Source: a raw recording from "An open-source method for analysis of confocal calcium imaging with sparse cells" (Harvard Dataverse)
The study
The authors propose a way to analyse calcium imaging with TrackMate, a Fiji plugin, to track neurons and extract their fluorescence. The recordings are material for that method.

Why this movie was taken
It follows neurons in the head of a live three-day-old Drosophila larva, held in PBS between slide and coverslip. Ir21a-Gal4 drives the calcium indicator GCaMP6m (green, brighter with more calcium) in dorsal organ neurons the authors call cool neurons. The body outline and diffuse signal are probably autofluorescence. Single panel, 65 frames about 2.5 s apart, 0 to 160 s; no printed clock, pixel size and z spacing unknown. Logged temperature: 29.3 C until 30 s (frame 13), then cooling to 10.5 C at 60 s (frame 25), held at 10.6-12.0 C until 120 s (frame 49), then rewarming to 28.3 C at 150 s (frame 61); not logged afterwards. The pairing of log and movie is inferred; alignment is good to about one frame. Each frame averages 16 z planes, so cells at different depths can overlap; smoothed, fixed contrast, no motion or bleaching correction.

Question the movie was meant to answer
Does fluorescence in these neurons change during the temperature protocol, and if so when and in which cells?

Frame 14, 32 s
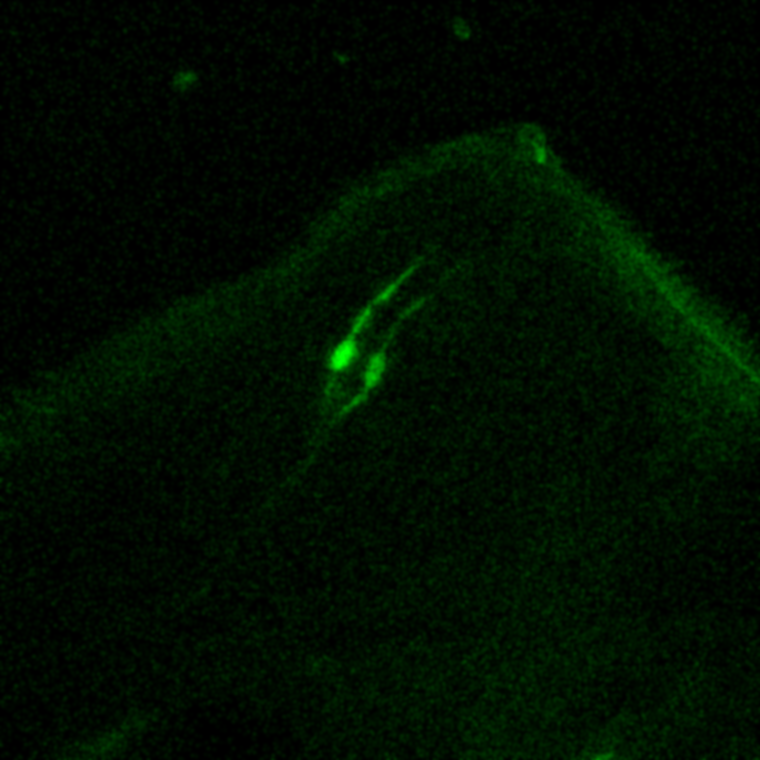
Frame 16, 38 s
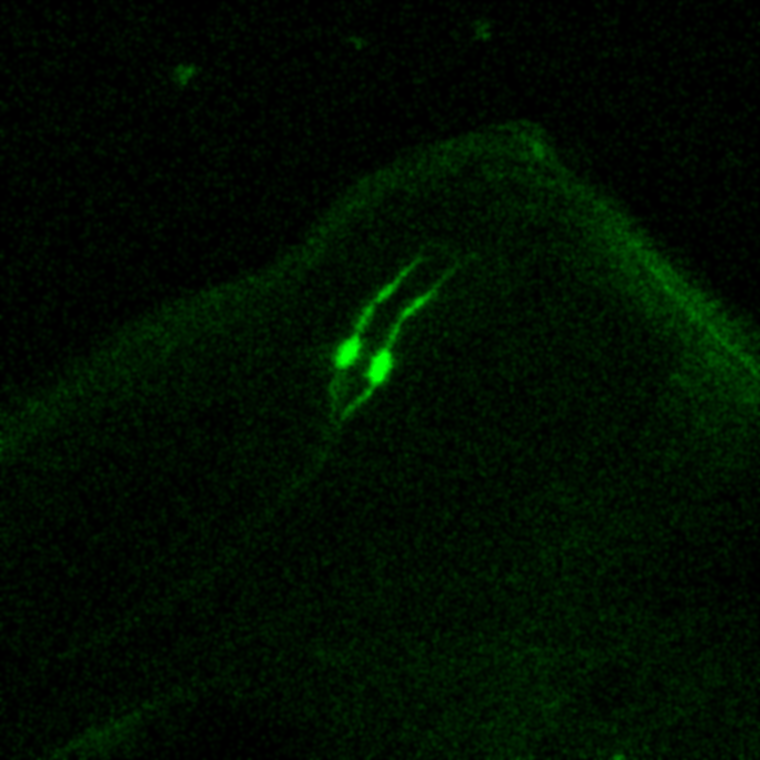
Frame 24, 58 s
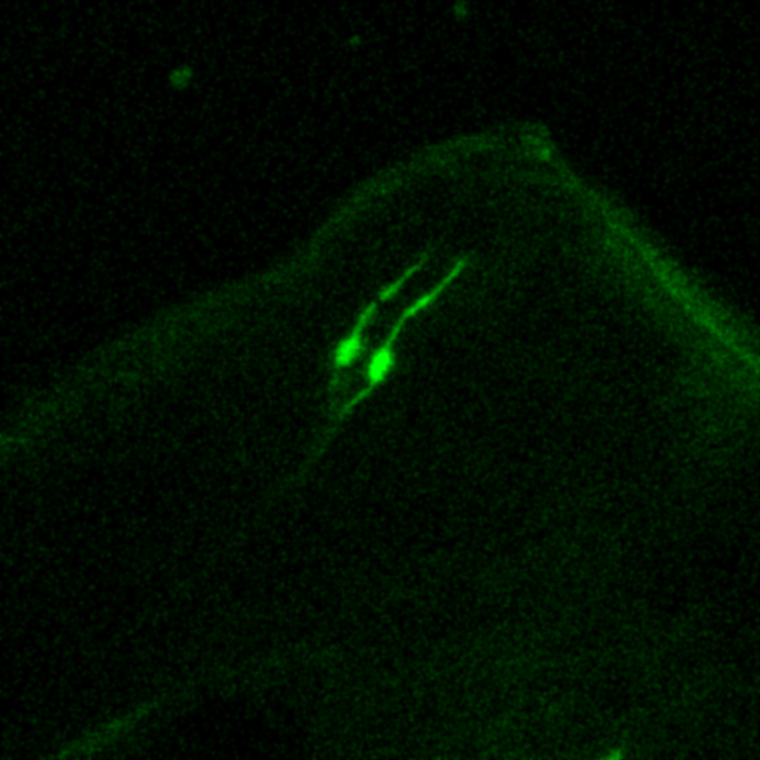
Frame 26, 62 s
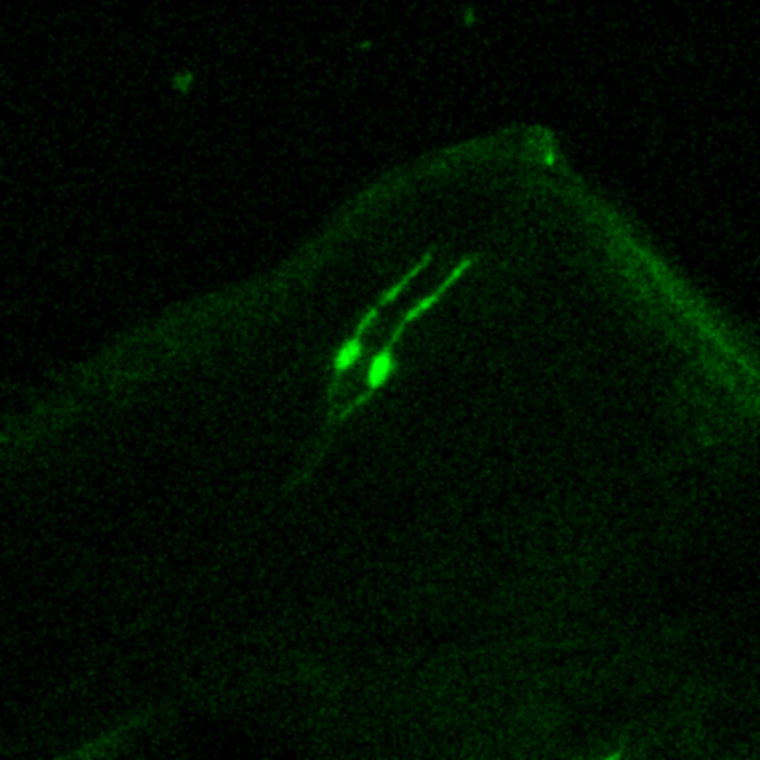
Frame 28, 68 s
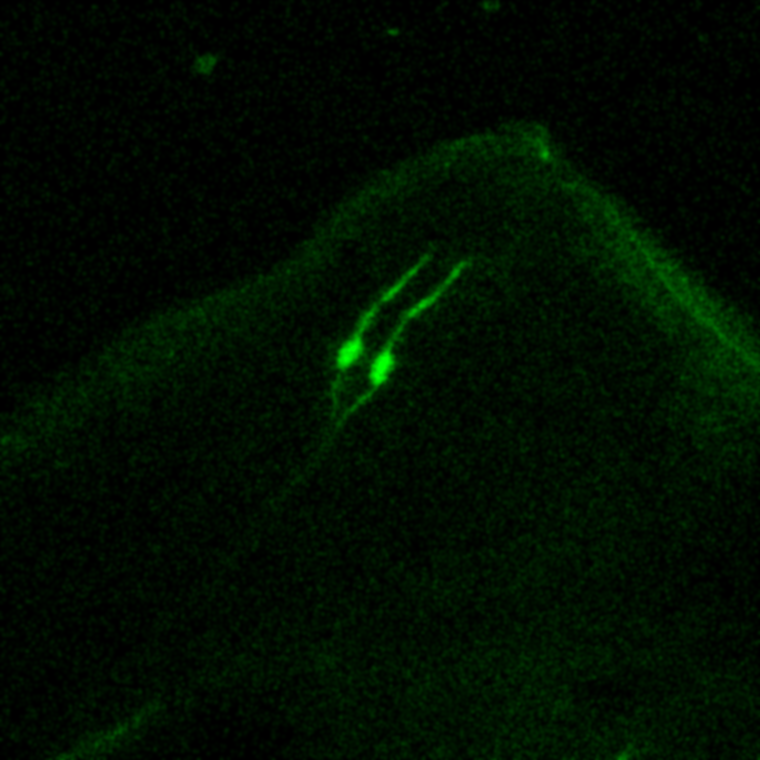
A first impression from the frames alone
A probable third Ir21a-Gal4 cell stays flat through 18 °C of cooling and outlasts its neighbours. Seen: the patch is part of the resting streak, does not become a bright soma like the other two during cooling, and at 135-160 s is separate, compact and brighter than the soma behind it. My earlier notes record a similar patch in both sister recordings. Established: three Ir21a-Gal4 cells per ganglion are reported, the most anterior being a B-type cool cell that should respond near 26 °C. Inference: this may be that cell, silent in this preparation. It could be inhibited, damaged, out of its osmotic working range, responding only above the tested state, or even falling slightly on cooling and recovering on warming, which the lit dendrite would mask. A weak positive response cannot be excluded either.

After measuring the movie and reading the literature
A third cool cell that ignores the cold
In two of three fly larvae, a dim third body beside two cold-sensing neurons shows no large brightening when chilled, while in the third larva the cell in the same place does light up, about 25 seconds late.

What is not tested comes first: no B-type marker, no separate depth planes, no record of osmotic history, and three animals only. The cause of the silence is therefore inference.

Each dorsal organ ganglion holds three cool cells labelled by Ir21a-Gal4: two fast A-type and one slower, most anterior B-type (PMC11459462). Here only two somata light up. Is the faint patch ahead of the first the third, unresponsive cell?

The patch is a separate structure in the image. At rest it is 12.6 px wide. In the cold, when the first neuron's dendrite lights, the profile narrows to about 8.5 px and shifts by about 2.5 px, as expected if a thin bright process runs over a dim round body. A fit separating the two gives a several-fold dendrite rise while the patch stays at 27-32 units, against 32-39 before and 25-27 after. Varying the assumed patch shape gives a cold-to-baseline ratio of 0.79-1.15, with bootstrap limits 0.66-1.48. The flank gives 0.78, and 0.42 after subtracting halo. So a large rise is excluded, but a modest rise or fall is not. The patch does end brighter than its neighbours, chiefly because the first soma drops to about 40 % of its own starting level.

The sister movies divide. In temphold_3 a dim third body rises 33 % before and 7 % (limits -2 to +17 %) after halo subtraction. In temphold_1 the equivalent body is clearly a cell: it stays within halo while its neighbours fire at 30-35 s, emerges at about 55 s, reaches half-maximum at 65 s, plateaus by 75 s and falls on rewarming. No large response therefore holds for 2 of 3 third bodies, and 1 of 3 counts against a general rule. The responder supports the patch's identity and shows the measurement would detect a response.

Averaging 16 planes overlays the dendrite and soma halo on the patch, so it could hide or create small changes. It could not hide a several-fold rise. Clipping affects the somata, not the patch in the main movie.

The likeliest reading is a third, probably B-type, cool cell that failed to respond strongly. The nearest paper, from the same laboratory, reports that B-type cells activate later and selectively lose baseline or response after prolonged hypertonic exposure; published methods from this laboratory collect larvae in 20 % sucrose. A legend giving seven cells from three animals for a prolonged hold would fit three, two and two responders, if these are those recordings. What remains new is small: individual baseline-visible examples and one strikingly late one. The original z planes would settle the overlap.

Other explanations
1. Swollen base of the first neuron's dendrite: about 8 %. The patch is wider than the lit dendrite, shifted by about 2.5 px, and does not follow that dendrite's several-fold rise.

2. A non-cool cell with ectopic expression, or an autofluorescent structure: about 20 %. Flatness in 2 of 3 movies fits it and neither flat movie excludes it; only temphold_1 argues against it.

3. Small hidden rise (up to about +30-50 %): possible within the fits (upper limits to 1.48). Compatible with the main reading; a response like the neighbours' is excluded.

4. Small fall on cooling: not excluded. The flank ratio is 0.78, or 0.42 after halo subtraction, and 8 of 12 fit settings give 0.79-0.86. Against it: the raw flank and the fitted component do not recover on rewarming (12-14 in the cold, 12-13 late). With strong halo subtraction a recovery would appear, so this stays open.

5. Delayed beyond the test: about 5 %. The delay was about 25 s in temphold_1, and this body stayed low through the whole hold.

6. Bleaching or drift: may explain part of the one-third slow fall (body signal falls about 8-12 %), but cannot hide a several-fold rise.

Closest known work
Nearest, PMC11459462 (opened): Ir21a-Gal4>UAS-GCaMP6m, 72 h larvae. The B-type DOCC is the most anterior, takes longer to activate, and with longer 20 % sucrose exposure loses detectable baseline or responds less, while A-type cells are unaffected. Same: selective failure, or lateness, of one anterior cell. What is left as new: single-animal examples of a baseline-visible third body with no large response (2 of 3), no recorded hypertonic exposure, and one example switching on about 25 s late. The paper's single-cell images and Supplementary Figure 5A were not visible to me and may show the same.

PMC8055001 (opened): same preparation, three DOCCs, responses sustained during a 60 s hold, S4 n = 7 cells from 3 animals; the passages read do not discuss a silent cell.

PMC4851551 (opened, passages): Ir21a-Gal4 labels three DOCCs. PMC9701816 (opened): same method, no A/B-type match. PMC10641456 (opened): no match to A/B-type terms.

PMC4299240, PMC8397275 and PMC10388512: tried, not available; known only as cited in PMC11459462.

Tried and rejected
Simple peak brightness of the patch (49-59 rest, about 105 at onset, 35 late) was rejected because the lit dendrite crosses it. Outline-only registration left residual motion, so local realignment was added. Dendrite-base explanation tested by width, centre shift and the other neuron's matched stretch. Added for this version: fits with 12 patch widths and centres, bootstrap over frames, halo-corrected ratios in temphold_3, and temphold_1 as a positive control. These removed my earlier claim that a fall on cooling is unsupported, and widened the limits. The earlier '+0 to +30 %' bound was too narrow. Raw temphold_3 shows an apparent 33 % rise that depends on halo subtraction to vanish.

